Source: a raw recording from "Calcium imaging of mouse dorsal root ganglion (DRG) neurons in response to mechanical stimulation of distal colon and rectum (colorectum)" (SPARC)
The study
The authors remove mouse colorectum with its spinal nerves and T12 to S1 ganglia still connected, keep them in 32–34°C Krebs solution, stimulate the colorectum mechanically (distension, mucosal shear) and then chemically, and image the ganglia to characterize colorectal afferents and locate them.

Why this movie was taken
It is one of many recordings made across animals, ganglia and stimuli; nobody chose it for what it shows. It films the T12 ganglion of mouse 20200612 (female, 20.1 weeks, zymosan group; the record does not explain the group). The file name indicates mucosal shear, fluid flow along the colorectal lining (20–30 ml/min in the protocol); 'Lyr1' may mean a focal layer, which is unsure. VGLUT2 sensory neurons express GCaMP6f (brighter when calcium rises); widefield. Only a small share of the neurons serve the colon. Top: fluorescence, reduced in size. Bottom: aligned, lightly smoothed local rise over baseline relative to surroundings (black none, white 4%); it hides field-wide changes, and movement, focus shifts, debris or dust can light it up. 175 frames, 0–34.8 s, one kept in 12, so brief events can be missed. The record's frame rate and pixel size do not fit this file; scale and stimulus onset are not recorded.

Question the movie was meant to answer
Does calcium change in any neurons of this ganglion during mucosal shear, and if so, where and when?

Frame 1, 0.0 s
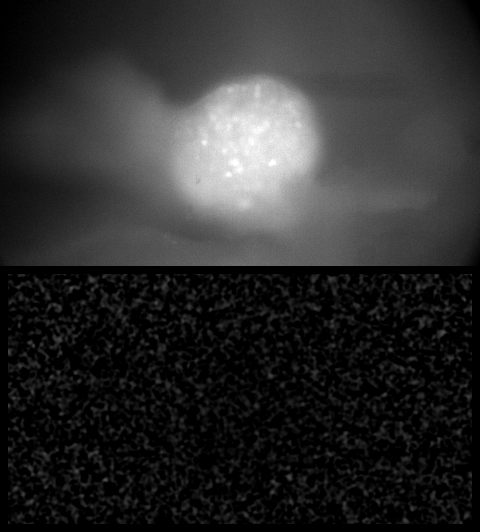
The T12 dorsal root ganglion houses the cell bodies of sensory neurons whose single axon splits, one branch running out to a peripheral target, the other into the spinal cord. A few of these neurons probably end in the colorectal wall, where fluid shearing the lining could open mechanically gated channels and trigger spikes. Spikes reaching the soma admit calcium through voltage-gated channels, and GCaMP6f reports that entry as a fast brightening. In lumbosacral ganglia of this kind of preparation it usually returns to baseline within 1–2 s [PMC6513768], and it stays up while firing continues. The experiment asks which somata, if any, do this during shear.

At the start, the ganglion is a rounded, glowing body continuous with fainter tissue on both sides, probably its nerve or root. Dozens of somata stand out as bright points, several clustered in its lower half, over a haze that is probably out-of-focus neurons and axons. Their steady brightness may reflect strong expression, shallow position, high resting calcium or poor health, so it does not identify active cells. The local-rise map is noisier in this first frame than a neuron's response might be. One soma just right of the midline in the upper half is marginally the strongest spot in the ganglion, but it does not stand clear of the grain. Whether shear has begun is unknown.

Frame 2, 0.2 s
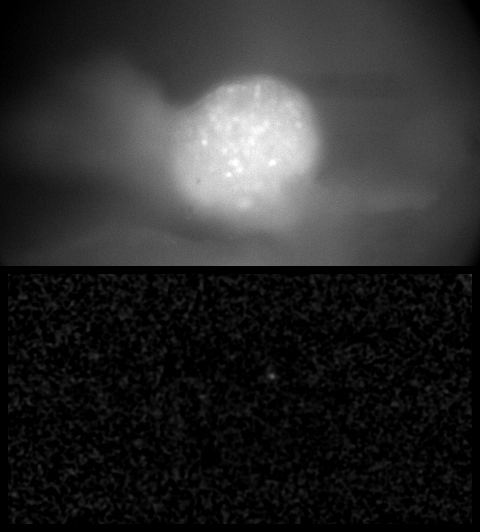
One neuron in the upper half of the ganglion, just to the right of its midline, may be starting to fire. A compact, roughly soma-sized spot now rises above the grain on the local-rise map, at perhaps 1–1.5% over baseline. The same place was marginally raised 0.2 s ago, hidden in the noisier first frame, so the rise was probably already under way when recording began. GCaMP6f can brighten this fast when one or a few spikes let calcium into the soma. The spot does not coincide with the brightest resting somata lower in the ganglion, which fits the caution that steady glow does not mark activity.

The rise is still small, and a slight tissue or focus shift could also produce it, so this is only a candidate until it grows, persists or decays like a calcium transient. Even if real, it could be spontaneous firing or a neuron serving another target, as shear timing is unknown. No other soma clearly joins it.

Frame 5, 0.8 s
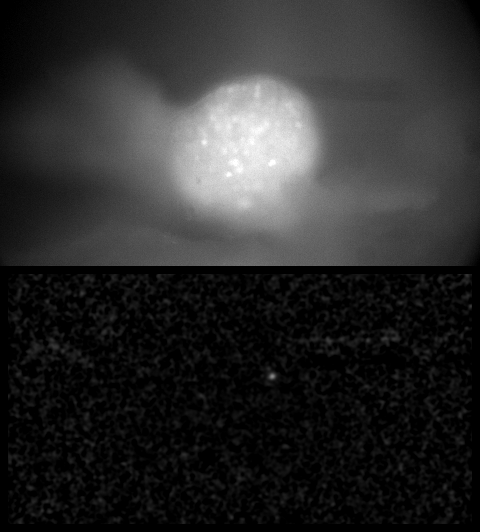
The candidate neuron right of the midline in the ganglion's upper half now looks like a real calcium response. Its soma-sized signal strengthens over about 0.4 s and then holds near its new level, probably about 2% over baseline. After a single spike GCaMP6f would already be fading, so this neuron is probably firing repeatedly, with calcium entering faster than it is pumped out or buffered. A slow internal release could also contribute.

Faint streaks and a patch appear in the dim tissue beside the ganglion, outside the somata, and suggest slight tissue movement. Movement alone should also light up the sharp-edged bright somata lower down; they stay dark on the map, which favours calcium in this one cell. A second, much weaker spot near the ganglion's left side rises briefly and is nearly gone by 0.8 s, too close to the grain to count as activity.

With the shear onset unknown, this firing cannot yet be tied to the colorectum.

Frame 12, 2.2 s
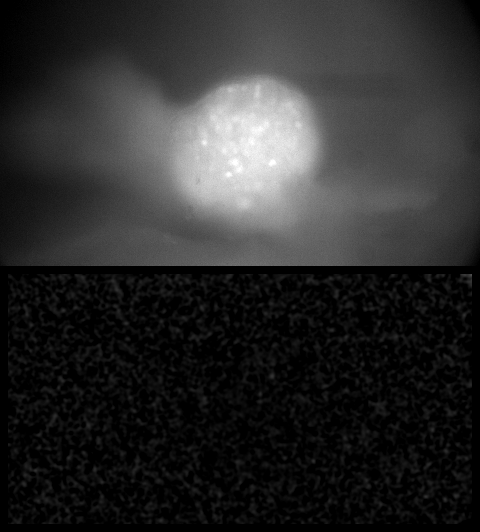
The neuron right of the midline has probably stopped or slowed its firing, and its soma is clearing calcium. Its signal weakens after 0.8 s, is brighter again at 1.6 s, then falls to little more than grain by 2.2 s. In sensory neurons generally, plasma-membrane pumps, exchangers, the endoplasmic reticulum and mitochondria remove calcium once spikes stop. The event, about 2 s long, fits a short burst, with the 1.6 s rebound perhaps marking a few further spikes, though that step is small. The earlier suggestion of sustained firing therefore holds only for a brief episode.

The streaks beside the ganglion come and go on a different schedule. They are absent at 1.6 s, when the neuron is bright, and faintly back at 2.0 s, as it dims, which further favours calcium over tissue movement.

No other soma rises clearly. One lone, self-ending response could be spontaneous as easily as shear-evoked, and only its recurrence or a known flow onset could help separate these.

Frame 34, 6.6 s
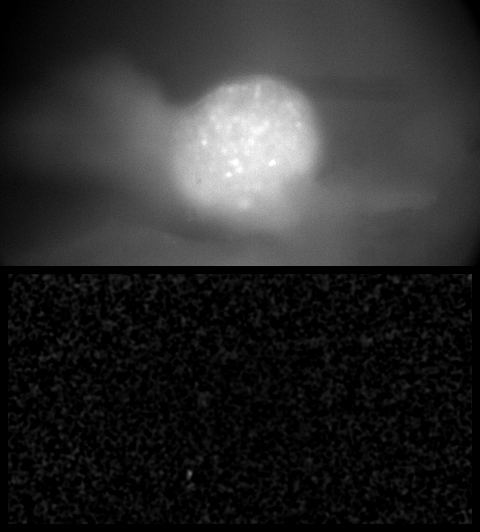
The flow through the colorectum has probably been switched on during these four seconds, yet the ganglion's neurons stay mostly quiet. The whole ganglion holds still until about 4 s, is nudged out of place between about 4.2 and 6.2 s by a tiny fraction of a soma's width, and then recoils. Excised tissue has no heartbeat or breathing, so mechanical coupling from the colorectum or its fluid line is the likely cause. In a distension recording of this same ganglion, the tissue likewise steps with each of four pressure pulses. The timing remains an inference, since no onset is recorded.

The soma right of the midline stays at the level of the grain, so its calcium has probably returned to baseline. Its earlier burst therefore came before the nudge, which makes spontaneous firing the better reading of it.

A small, sharp rise appears at 6.4–6.6 s on the ganglion's lower-left margin, with nothing there at 5.8 s. I doubt it is a neuron firing. It is narrower than the earlier response, lies beside a dark surface speck and comes just as the tissue moves. A faint patch near the left side comes and goes close to the grain, and slow focus change could explain it.

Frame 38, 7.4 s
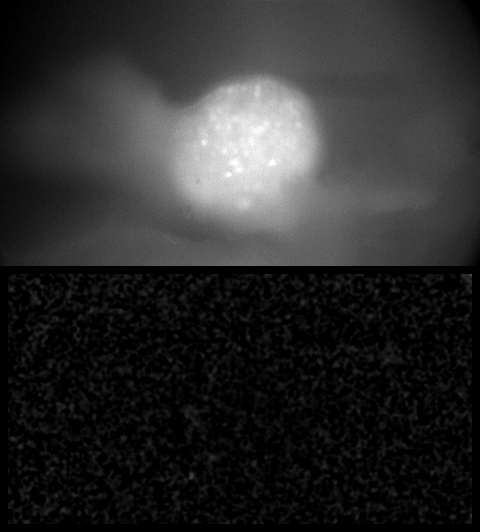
The ganglion has begun to tremble rhythmically, so fluid is probably moving through the colorectum, yet no soma shows a convincing calcium rise. The tissue now shifts back and forth by a tiny fraction of a soma's width, as a pulsing pump could make it do. The small signal at the lower-left margin looks even less like a firing neuron in this light. It drops almost to grain by 6.8 s, is nearly absent at 7.0 and 7.2 s, and returns as a sharp point at 7.4 s. A sensory soma usually clears calcium over several tenths of a second or longer, so a narrow spot that vanishes and flickers back suggests a surface speck moving with the tissue. One brief spike cannot be excluded at this sampling.

The patch near the ganglion's left side strengthens to about 0.5% at 6.8–7.0 s before it sinks into the grain. A small calcium entry is possible, though that spot also follows slow focus changes. The neuron that responded earlier, right of the midline, does not fire detectably, so the presumed start of flow has not recruited it.

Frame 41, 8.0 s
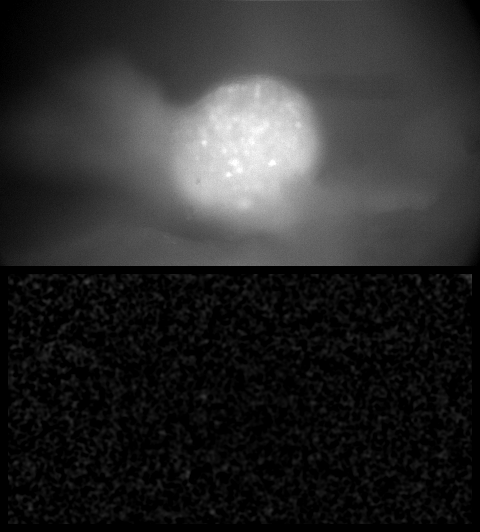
The ganglion's neurons remain quiet, with no soma showing a calcium rise that grows or lasts. The neuron right of the midline stays in the grain, so its early burst has not recurred detectably.

The signal at the lower-left margin sharpens at 7.6 s into a narrow crescent, weakens at 7.8 s and is nearly lost by 8.0 s. Its decline alone could pass for calcium clearance, but a firing soma would be expected to brighten as a rounded body. A crescent that repeatedly returns at the same edge fits a small structure shifting against the glowing tissue better. Faint, shapeless patches in the dim tissue left of the ganglion, and slightly softer somata at 8.0 s, also suggest slight movement or a focus change.

A weak spot near the ganglion's left side appears at 8.0 s. It barely exceeds the grain and would have to persist to suggest firing. Nothing here indicates a shear response, though sparse spikes could go undetected.

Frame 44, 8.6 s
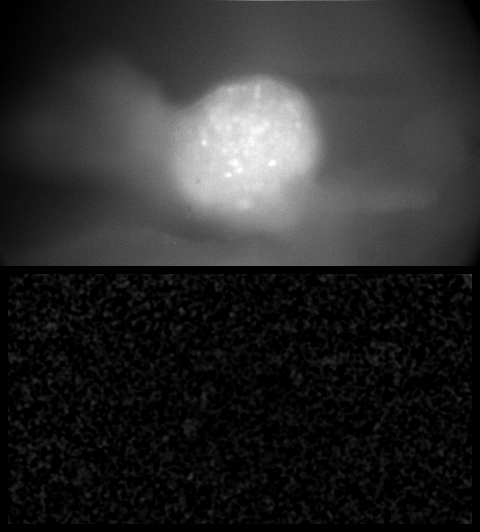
One neuron near the ganglion's left side may have fired a spike or two, but the evidence is weak. The faint spot seen there at 8.0 s is slightly clearer at 8.2 s, persists at 8.4 s and is nearly lost by 8.6 s. It lies where a similar spot brightened at about 0.4 and 7.0 s, and a soma would stay put in this way. A rise and fall over roughly half a second would fit a small calcium entry followed by clearance. It reaches only about 0.6%, becomes elongated, and sits where brightness also follows slow focus changes, so a fixed structure moving in and out of focus is an equal candidate.

A broader, diffuse haze appears closer to the left margin at 8.4 s and lies in a slightly different place at 8.6 s. Blurred light from a deeper active neuron could look diffuse, but it should stay put, so a small tissue or focus shift is more likely. Faint streaks beside the ganglion's right edge at 8.6 s support this.

The neuron right of the midline stays quiet, and no group of somata responds together, so shear-evoked activity remains undemonstrated.

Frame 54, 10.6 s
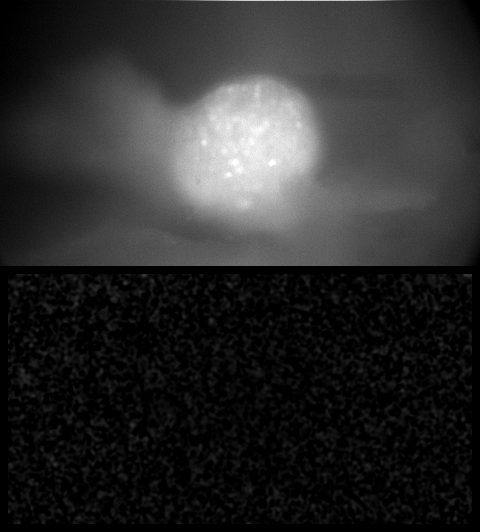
The ganglion's neurons stay quiet for these two seconds, and no soma rises above the grain in a way that lasts or decays like a calcium transient. The neuron right of the midline remains at baseline, now about eight seconds after its burst. The left-side spot that might have been a spike or two does not clearly recur, and the haze near the left margin fades by about 9.2 s, so neither gains support as firing.

The narrow signal at the lower-left margin flares again at 8.8 s into a small crescent, fades through 9.2 s, is absent at 9.6 s, returns at 10.0 s and is nearly gone by 10.2 s. Its flicker at a fixed edge, without a rounded soma, again favours slight movement of a surface structure, and the ganglion is indeed still trembling.

That trembling suggests fluid is flowing, so the silence is informative. In other mouse work, mucosal afferents are rare in the splanchnic nerves that feed the thoracolumbar ganglia, about 4% of their mechanosensitive fibres, and answer light stroking with only a brief burst [PMC6288476]. Few T12 neurons may therefore sense shear, and spikes too sparse to detect here could also be missed.

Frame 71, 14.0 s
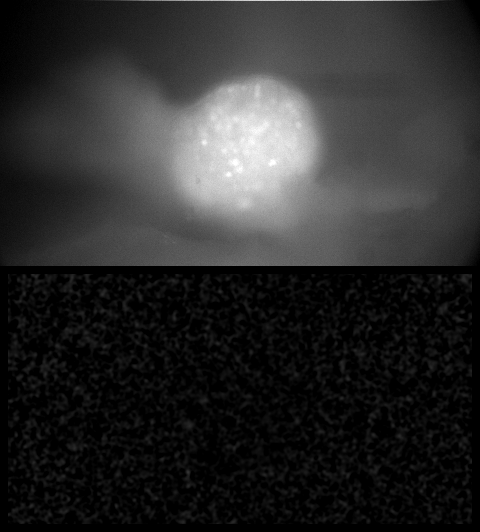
The ganglion's neurons stay quiet for another three seconds or so, with no soma showing a rise that clearly exceeds the grain. The neuron right of the midline remains at baseline, so its early burst is still unrepeated after about 12 s. The signal at the lower-left margin flickers up as a sharp point at 11.0 s, more faintly at 12.6 s and again at 14.0 s, with darkness between. That is the behaviour of a small surface structure moving with the trembling tissue, not of a soma clearing calcium.

A faint, diffuse patch appears just inside the ganglion's left margin at 13.4 s and is still present, slightly displaced, at 14.0 s. A deeper neuron blurred by overlying tissue could look like this, but a similar haze also came and went near this margin around 8.5 s, and equally vague patches lie in the dim tissue outside the ganglion. Slight movement or focus drift is therefore at least as likely.

No sampled soma shows the sustained calcium expected of a strongly firing shear afferent, though sparse spikes between samples could be missed.

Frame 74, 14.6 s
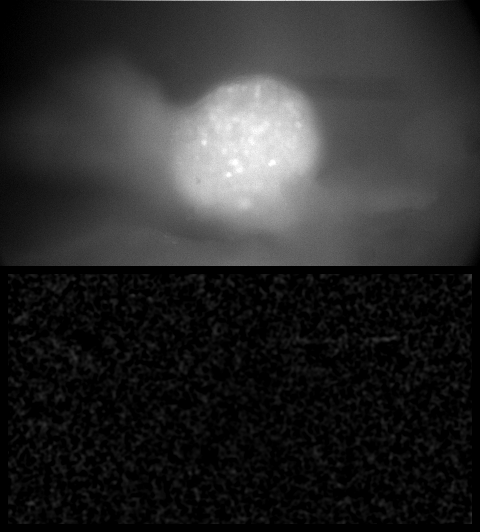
A deeper neuron near the ganglion's left margin may have briefly raised its calcium, but tissue movement remains at least as good an explanation. The faint patch from 14.0 s stays in nearly the same place, becomes slightly broader and clearer by 14.4 s, and is lost in the grain by 14.6 s. Holding position for about 0.4 s favours a blurred soma a little more than the earlier wandering haze did. Its irregular outline and near-noise strength argue against confidence. Loss within 0.2 s is quick for clearance from a large soma, although so weak a signal could cross the detection limit that fast.

Thin streaks appear beyond the ganglion's right side at 14.4 s and persist at 14.6 s, along a shadow edge in the dim tissue. They contain no visible somata and probably mark a small shift, which could also have altered the patch. The neuron right of the midline stays quiet, so no shear response is demonstrated.

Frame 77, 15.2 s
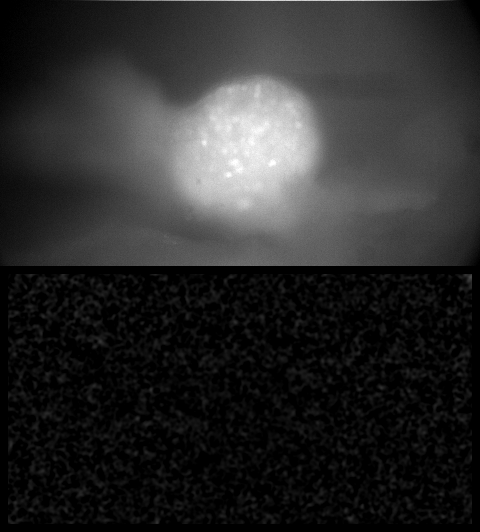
The ganglion's neurons remain quiet, and none shows a calcium rise that can be separated from the grain with confidence. A faint smudge near the ganglion's left side at 14.8 s gives way to another, slightly lower and closer to the margin, at 15.0 s, and both are essentially lost by 15.2 s. A firing soma would stay in place while its calcium cleared, so this shifting haze weakens the earlier suggestion of a deeper active neuron there, although the signals are too weak to settle it.

The streaks beyond the right side are already gone at 14.8 s, as expected if they marked a brief tissue shift. The neuron right of the midline shows no second burst. If shear is under way, it is not driving any visible soma strongly enough to hold its calcium up, but isolated spikes could still go undetected.

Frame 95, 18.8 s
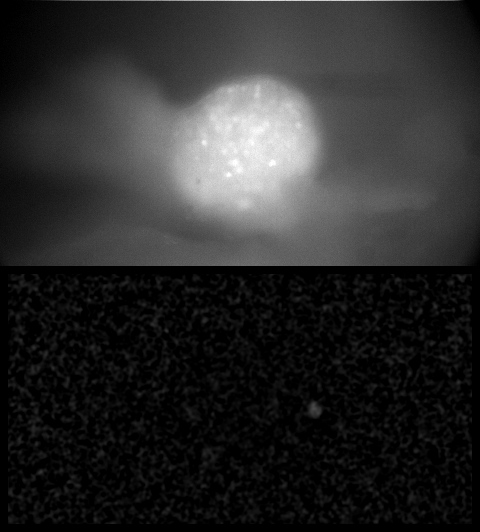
A second neuron, at the ganglion's right margin near mid-height, has very probably begun to fire. A trace is present there at 17.6 s, a compact, soma-sized rise stands clear of the grain by 17.8 s, and it climbs to about 1.2% at 18.6 s, holding its place at 18.8 s. A climb lasting about a second is slow for one spike, so calcium from repeated spikes is probably summing.

The ganglion's steep brightness edge makes movement a concern, but a shift should light a strip along the margin or the sharp bright somata, and neither appears. The spot is also rounded, unlike the flickering structure at the lower-left margin.

Two deeper neurons may have been weakly active just before. Blurred patches low in the ganglion, one near its lower edge and one in its left half, rise to about 0.6% at 16.8–17.2 s and fade within half a second or so. The one near the lower edge lies where a recording focused on another layer of this ganglion shows a sharp soma with repeated transients, so it is probably a real cell seen out of focus. The left-half patch is faintly back at 18.8 s.

The neuron right of the midline stays quiet, so the two do not fire together. The ganglion has been trembling for over ten seconds, so if that marks flow, the right-margin response is not tied to its onset and could be delayed or spontaneous.

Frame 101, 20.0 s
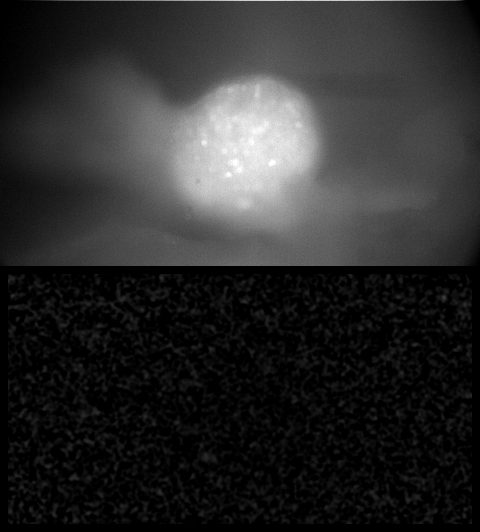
The neuron at the ganglion's right margin has probably stopped firing and is clearing its calcium. Its soma-sized signal is already weaker at 19.0 s, lingers on a small shoulder to about 19.6 s in the same place, and is nearly lost in the grain by 19.8 s. A decline over about a second fits GCaMP6f dimming as pumps and internal stores remove calcium, and strengthens the case for a short burst. A tissue shift would more likely reverse abruptly or flicker.

The deeper candidate low in the ganglion's left half may be weakly active. Its patch stays put where it rose around 17 s, is clearest around 19.2–19.6 s and lingers faintly at 20.0 s, which makes it a tentative responder. It is diffuse, barely above the grain and slow, so a focus change remains possible. Another smudge near the left side fades after 19.4 s. Neither clear burst so far has been sustained, and a link to shear is still undemonstrated.

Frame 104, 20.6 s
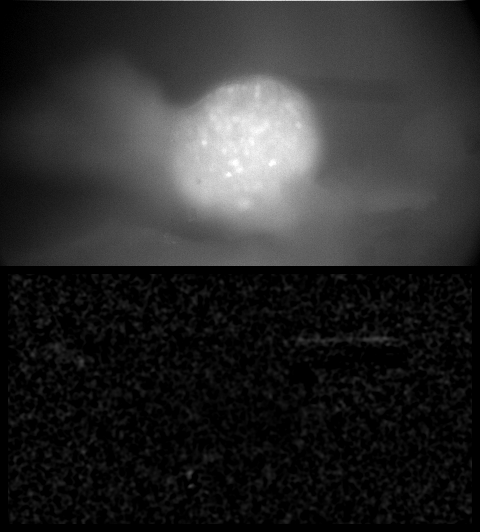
Tissue or fluid beside the ganglion shifts at 20.6 s, while no neuron shows a clear new calcium rise. A thin streak appears abruptly beyond the right side, along the shadow edge that lit up near 14.5 s, with a dark band beneath it. Paired gain and loss of light is what a displaced edge produces, and there are no visible somata there. The ganglion itself has barely moved at this moment beyond its usual small tremor, so the shadow edge is displaced largely on its own. The upper right margin loses some signal, so nearby blurred light may be altered too.

The tentative deeper neuron low in the left half holds its place and nearly its strength from 20.0 through 20.4 s and is only a little weaker at 20.6 s. So slow a signal does not look like a single calcium entry being cleared. Continued sparse firing or a small focus change would fit better. Nearby, the narrow lower-left margin signal returns at 20.4 s and splits into two small points at 20.6 s, again unlike a rounded soma. Both neurons that probably fired earlier stay quiet, so no shear-driven activity is evident here.

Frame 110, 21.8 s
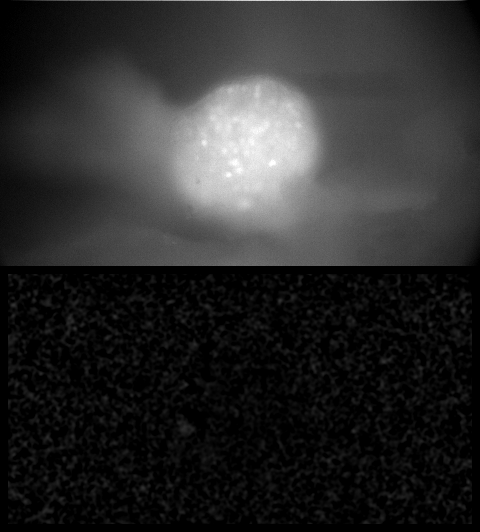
Dim tissue or fluid beside the ganglion keeps shifting, while no neuron in the ganglion clearly fires. The streak beyond the right side is present at 20.6–20.8 s, nearly gone at 21.0–21.2 s, back more weakly at 21.4–21.6 s and lost by 21.8 s. A faint patch in the dim tissue far to the left follows the same schedule. The ganglion itself only trembles, roughly twice a second at this sampling and by a tiny fraction of a soma's width, and does not follow the streak. Excised tissue has no breathing or heartbeat, and pulsing flow through the colorectum is the likely driver of that tremor, though a faster pulse could look this slow when so few frames are kept.

A diffuse patch just inside the left margin emerges at 21.6 s and tightens toward soma size by 21.8 s, near where haze appeared around 14 s. A deeper neuron firing again could do this, but signal loss right beside it suggests displaced tissue. The tentative deeper neurons also flicker near the grain, the one low in the left half up to about 21.4 s and the one near the lower edge at 21.4–21.6 s. The right-margin neuron's site is barely raised from 20.8 s, too little to call firing at a steep edge. The neuron right of the midline stays quiet.

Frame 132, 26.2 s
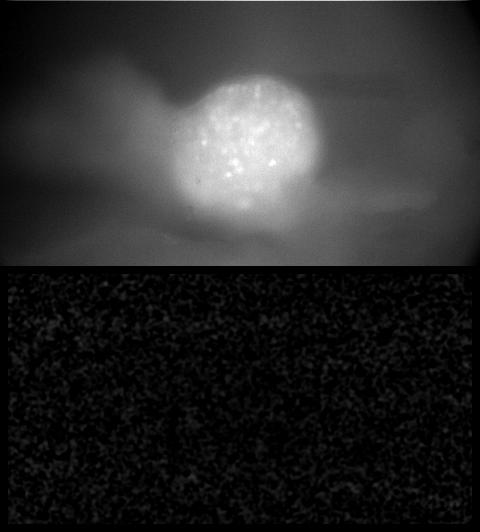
One neuron just inside the ganglion's left margin may be firing in brief, separate episodes, though movement at that edge still competes. The patch seen at 21.8 s is lost in the grain at 22.6 s, is back in almost the same place and more compact at 23.2 s, then leaves only a thin trace at 24.0 s and nothing clear by 24.8 s. Two small calcium entries, each cleared within about a second, would fit this, and the repeated position favours a fixed soma over drifting haze. No streaks accompany the 23.2 s return beyond the ganglion's right side, and the ganglion's small tremor continues throughout without lighting this spot each time. However, the signal becomes elongated rather than rounded and barely exceeds the grain, so it remains tentative.

The deeper candidate low in the left half shows again as a small spot at 25.4–25.8 s, with the lower-left surface structure flickering beside it, which leaves movement open there too. By 26.2 s the ganglion is quiet again, apart from that flicker. Both probable earlier responders stay at baseline, and no sustained or shared response points to shear.

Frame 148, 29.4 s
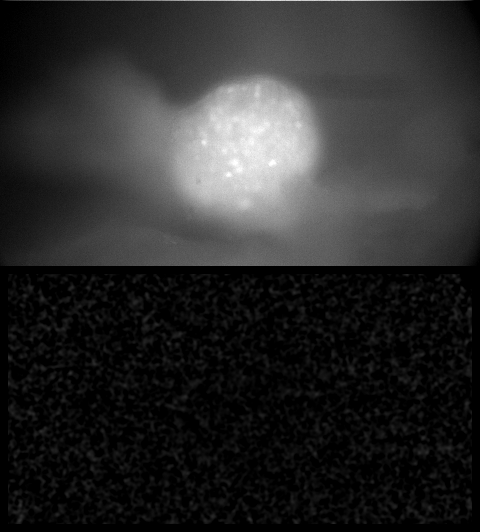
The ganglion's tremor dies away at about 27.6 s, so the flow has probably been switched off, and its neurons stay quiet through the change. None shows a calcium rise that stands clear of the grain. At 26.4 s the lower-left surface structure and a patch just inside the left margin light up together as the ganglion makes one of its largest jolts, and both fade within a few tenths of a second. That pairing fits movement and cautions against reading this margin as a neuron.

A diffuse patch inside the left margin at 27.2 and 27.8 s persists to about 28.2 s, when signal is lost beside it and the somata are at their softest so far. It is lost by 28.4 s, so a brief focus shift explains it better than calcium and adds little support for separate firing episodes there. By 29.4 s only a thin, faint trace lies near that margin.

The neurons right of the midline and at the right margin, the two likeliest responders, remain at baseline, so neither short burst has recurred detectably. If the tremor marks the flow, its end evokes no visible response either, although isolated spikes, deep neurons or slight defocus could hide weak ones.

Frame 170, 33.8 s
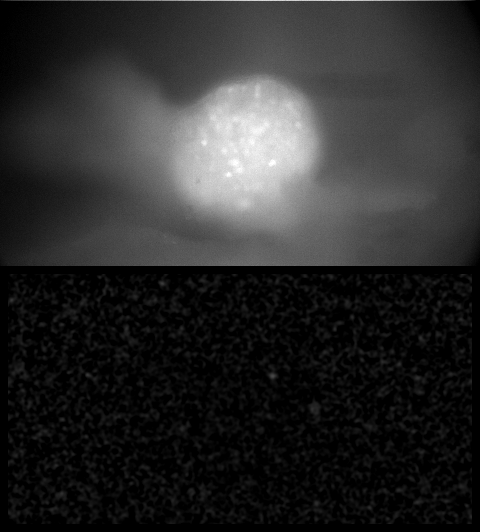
The neuron right of the midline in the ganglion's upper half has very likely fired a second burst, about 31 s after its first. Its soma is in the grain at 30.8 s, begins to rise by 31.0–31.2 s, peaks at 32.0–32.4 s at about 3.4% over baseline, holds near 3% to 33.0 s and falls to about a third of its peak by 33.8 s. A climb of over a second, then a plateau, implies that calcium from repeated spikes is summing, and the fall fits clearance once they slow or stop. The signal stays rounded and fixed, with no streaks nearby at its peak, so movement is an unlikely cause.

This recurrence strengthens the case that the first event was real. Both bursts fall outside the period when the ganglion trembled, and this soma also fires brief bursts in distension recordings of the same ganglion without following the pressure steps. Intermittent firing unrelated to shear is therefore the better explanation, though a slow input from the gut cannot be excluded.

A patch appears at the right margin from about 33.4 s, reaches roughly 0.6% at 33.6 s and is slightly weaker at 33.8 s, exactly where the second responder lay. That neuron may have fired again, weakly.

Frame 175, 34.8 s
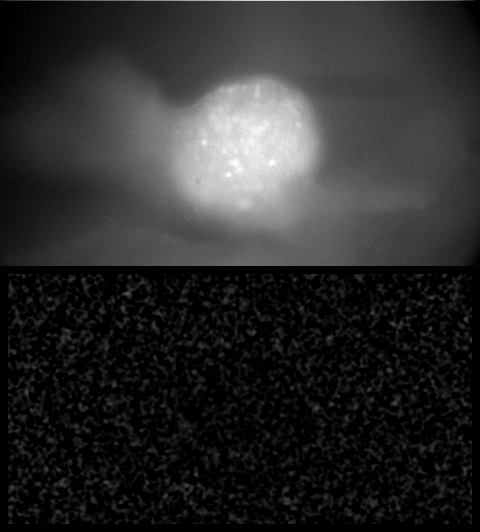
The neuron right of the midline is still above baseline after its second burst. Its soma keeps a small, fixed signal, level at about 1% at its centre from 33.8 through 34.4 s and slightly lower at 34.6 s, so the sharp fall was followed by a plateau and not a smooth decay. In similar ganglia GCaMP6f takes 1–2 s to return to baseline [PMC6513768], so ordinary clearance explains part of this, but a level tail suggests a few late spikes. Slow calcium release by mitochondria could also contribute. The signal drops at 34.8 s, but the grain is stronger in that last frame, so this is not a reliable endpoint.

The patch at the right margin fades by 34.0–34.2 s and rises again at 34.6–34.8 s in the same place. The second responder may therefore be firing weakly again, but so small a signal, ending in the noisiest frame, does not settle it. A smudge inside the left margin at 34.0 s is brief, and the streak along the shadow edge beyond the right side at 34.6 s again marks movement outside the ganglion.

Over the whole recording, one neuron very likely fired two bursts and another probably fired one, with possible weak repeats. Neither sustained its response. The first neuron's bursts came before and after the period of tremor that probably marks the flow, so neither response can be assigned to mucosal shear.

